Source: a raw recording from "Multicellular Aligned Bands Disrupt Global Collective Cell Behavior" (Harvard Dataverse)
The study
The authors confine primary cells to small adhesive islands on a soft gel and examine how they behave as a group. The archive also holds separate time-lapse and calcium-depletion experiments; equal numbers there need not mean the same island.

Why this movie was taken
It is one of many untreated islands followed daily to record their course in standard medium (DMEM, 10% FBS). The cells are pig aortic valve interstitial cells (type inferred from the paper) on a circular collagen island, nominally 400 µm across, on ~20 kPa polyacrylamide gel. Grey is 10x phase contrast, about 1 µm per pixel (inferred); there is no fluorescent marker. The four frames are culture days 1-4, at 0, 27.5, 50.8 and 80.1 h; day 1 is about 24 h after seeding. Per the paper, medium was changed every 48 h and a caspase dye (not shown) was added before imaging. Single cells cannot be followed between frames. Focus, contrast and position vary between visits; black margins lie outside the camera field. Background was evened out and one fixed contrast applied.

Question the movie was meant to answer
How do the number, shape and arrangement of cells on a confined island compare from day to day?

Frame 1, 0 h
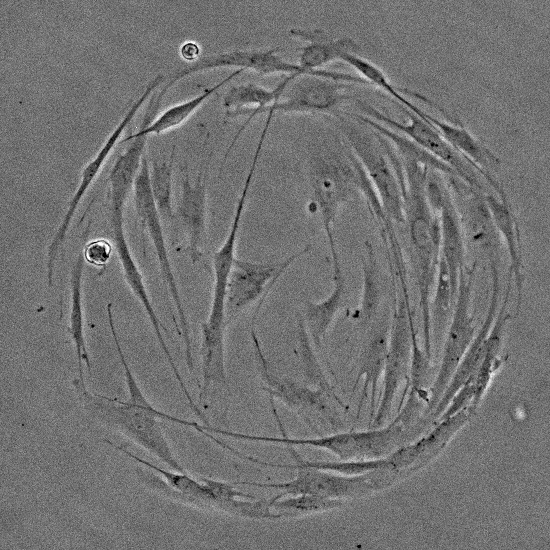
Valve interstitial cells are the fibroblast-like cells that maintain the collagen-rich matrix of the aortic valve leaflet, and in culture on stiff surfaces they are known to become contractile, myofibroblast-like cells. Here they can grip only a disc of collagen on an elastic gel. They pull on it through integrin adhesions and actomyosin, and on one another wherever they make contact, so a crowded island can behave as one contractile sheet. The daily series asks how cell number, shape and arrangement develop under that confinement in ordinary serum medium.

About a day after seeding, the cells have attached and spread but do not yet form a closed layer. Most are long spindles with thin processes, some spanning much of the island, and bare substrate remains between them, especially in the centre and on the left. Cells at the border bend along it and trace the circle, as expected where adhesive ligand ends; many interior cells instead lie roughly parallel to one another, most densely on the right. Overlapping processes suggest contact, though phase contrast cannot show junctions or force. Two cells are round and refractile, one at the left margin and one just beyond the upper edge; they could be dying, poorly attached or, less likely given their granular contents, dividing.

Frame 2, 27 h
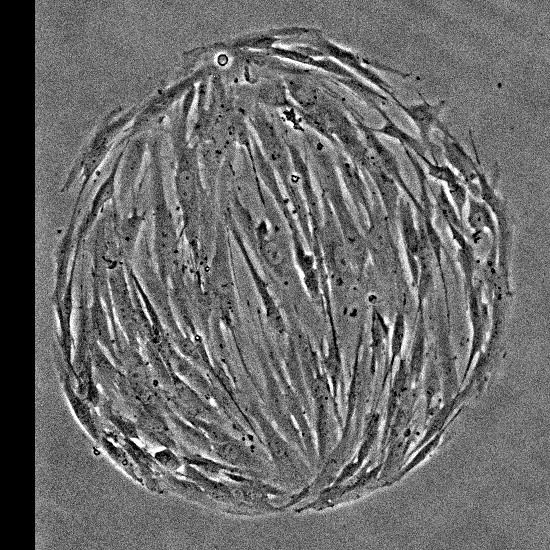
The cells have filled the island, turning a loose network of spindles into a nearly continuous, crowded layer. The bare centre and left side are now covered by closely packed elongated cells. Division in serum is the likeliest source of the extra cells, with further spreading closing gaps; migration within the island could redistribute cells but not add them, and no division is caught here.

Crowding has also extended the alignment. Interior cells now share a roughly top-to-bottom axis and fan together towards the upper and lower poles, while border cells still follow the circle. In other confined spindle-cell layers, neighbour alignment combined with a guiding edge gives a similar two-pole pattern, so that is probably the mechanism here. The layer still reaches about the same circular outline, so any contraction has not visibly pulled it off its adhesive border. A round refractile body at the upper rim and scattered dark granules may reflect some death or debris, but do not establish it.

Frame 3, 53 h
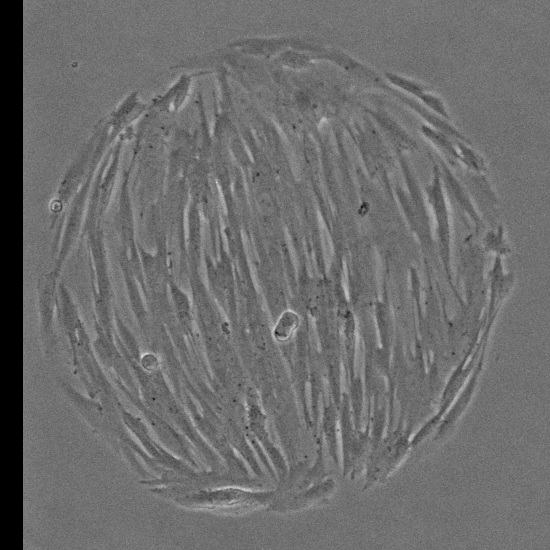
The valve cells hold the island as a nearly closed layer, but their border has now opened beside the lower pole. Just to the right of that pole a small notch of bare substrate, only a few cell widths across, separates the border cells lying crosswise beneath the pole from the arc that climbs the right side; a continuous margin covered this stretch at 27 h. The notch sits close to one end of the alignment axis, where long cells meet the edge. Tension along the axis is a probable cause, but local rearrangement or loss of a border cell would look the same. The border also looks thinner at the lower left, though lower contrast exaggerates this.

Inside, the order is kept and slightly refined. In the lower left, cells that slanted toward the lower pole now stand somewhat more steeply, and the tight convergence at that pole has loosened, with many long cells ending against the crosswise border cells. Neighbour alignment under crowding probably drives this, with the edge still steering the outermost cells.

Two smooth, refractile cells sit within the layer, one round and one capsule-shaped. They look more like mitotic cells than the earlier granular ones, and the elongated one could be late in division, but without visible chromosomes or a clear furrow, dying or loosely attached cells remain possible. The overall outline keeps its size, so contraction has not broadly detached the sheet.

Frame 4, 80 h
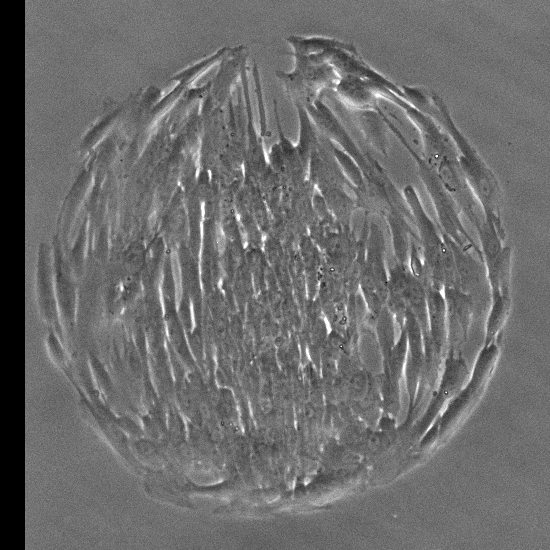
The sheet has opened deeply at its upper pole. Where a continuous, flat border arc closed the circle a day earlier, a wedge of bare substrate now runs inward for about a fifth of the island's diameter, crossed by a few straight, thin strands. The cells facing it have smooth, concave edges drawn between anchored points, the shape expected of tissue under tension. The aligned cells probably pull along their shared axis and the sheet gave way where they converge on the border. The strands could be stretched cells or processes left as the layer retracted. In fibroblast discs on soft supports, the layer likewise retracts and condenses toward the centre (PMC8478414). Local death or detachment, perhaps aided by a medium change, could also have started the gap; its onset and speed fall between visits.

The small notch beside the lower pole has been covered again, so the layer could close one gap in its border while a larger one opened at the opposite end. Elsewhere the outline holds, and failure is local.

The central cells look shorter and more compact, and their order has slackened, although the top-to-bottom axis remains; longer spindles persist along the flanks. Shortening as the released sheet retracts is a likely reason. Continued division is also possible, but the number of cell profiles across the axis shows no rise, and sharper contrast exaggerates the texture. The two refractile cells are no longer recognisable, and their fate is unknown.

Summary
Valve interstitial cells grip the collagen disc and probably pull on it and on each other, and crowding, neighbour alignment and the adhesive edge together shape the group. At 0 h (day 1) they form a loose network of long spindles covering roughly half the disc: border cells trace the circle, and many interior cells already lie roughly top to bottom. By 27 h the bare areas have filled, probably through division and spreading, and interior cells fan together towards two poles. By the third visit (51 h) the interior order is kept and slightly refined, the lower convergence has loosened, and the border has a small notch just beside the lower pole. By 80 h that notch is covered again, but the upper pole has opened into a bare wedge about a fifth of the diameter deep, with smooth, concave edges and a few thin strands, and the central cells look shorter and less well ordered. This suggests that tension along the shared axis overcame local anchorage or cohesion, although force was not measured and local death or detachment could have begun it. The rest of the outline holds its size.

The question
The movie answers this partly. Cell number very probably rises from 0 to 27 h, when spindles with bare gaps become a nearly continuous layer. Later numbers cannot be judged reliably, because boundaries are hard to resolve; the count of cell profiles across the axis shows no clear rise after 27 h. Shape stays mostly elongated through 51 h; at 80 h central cells look shorter while flank cells remain long. Arrangement is answered best: a circular border with partial interior alignment (0 h), two-pole order (27 h), much the same order with a small border notch at the lower pole (51 h), then the same axis, with weaker central order and a deep breach at the upper pole (80 h). Daily sampling leaves the cause and timing of the breach unresolved.

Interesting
First, both border gaps lie near the ends of the alignment axis, yet the early lower notch healed and the upper pole, still continuous at 51 h, failed. Aligned tension may select the poles, with border repair deciding which gap grows. Two other untreated islands also opened near an end of their own axis, one by 51 h and one by 80 h, and a third, joined to a neighbouring island, had lost much of its sheet by 80 h beside a compact, rounded mass. Confidence is moderate for position, low for cause. Mapping gaps across more islands, with traction microscopy and myosin inhibition, would test this.

Second, the top-to-bottom axis is already present when the island is sparse and stays within about 10 degrees to 80 h, although a circle favours no direction. Early cells may seed the later order. Three of the four islands compared have axes within about 25 degrees of one another, while the joined one lies far off, roughly along its bridge. That is too few to separate a dish-wide cue from local seeding. Confidence is moderate for persistence, low for cause. Axes from many islands in one dish, with their orientation on the stage, would decide.

Third, the short central cells at 80 h could be compacted by retraction, or could be overlapping in layers. Another island shows the same short-textured centre together with a breach, which favours a link to retraction. Confidence is low. Confocal imaging of nuclei and actin, with a division label, would separate compaction, layering and proliferation.

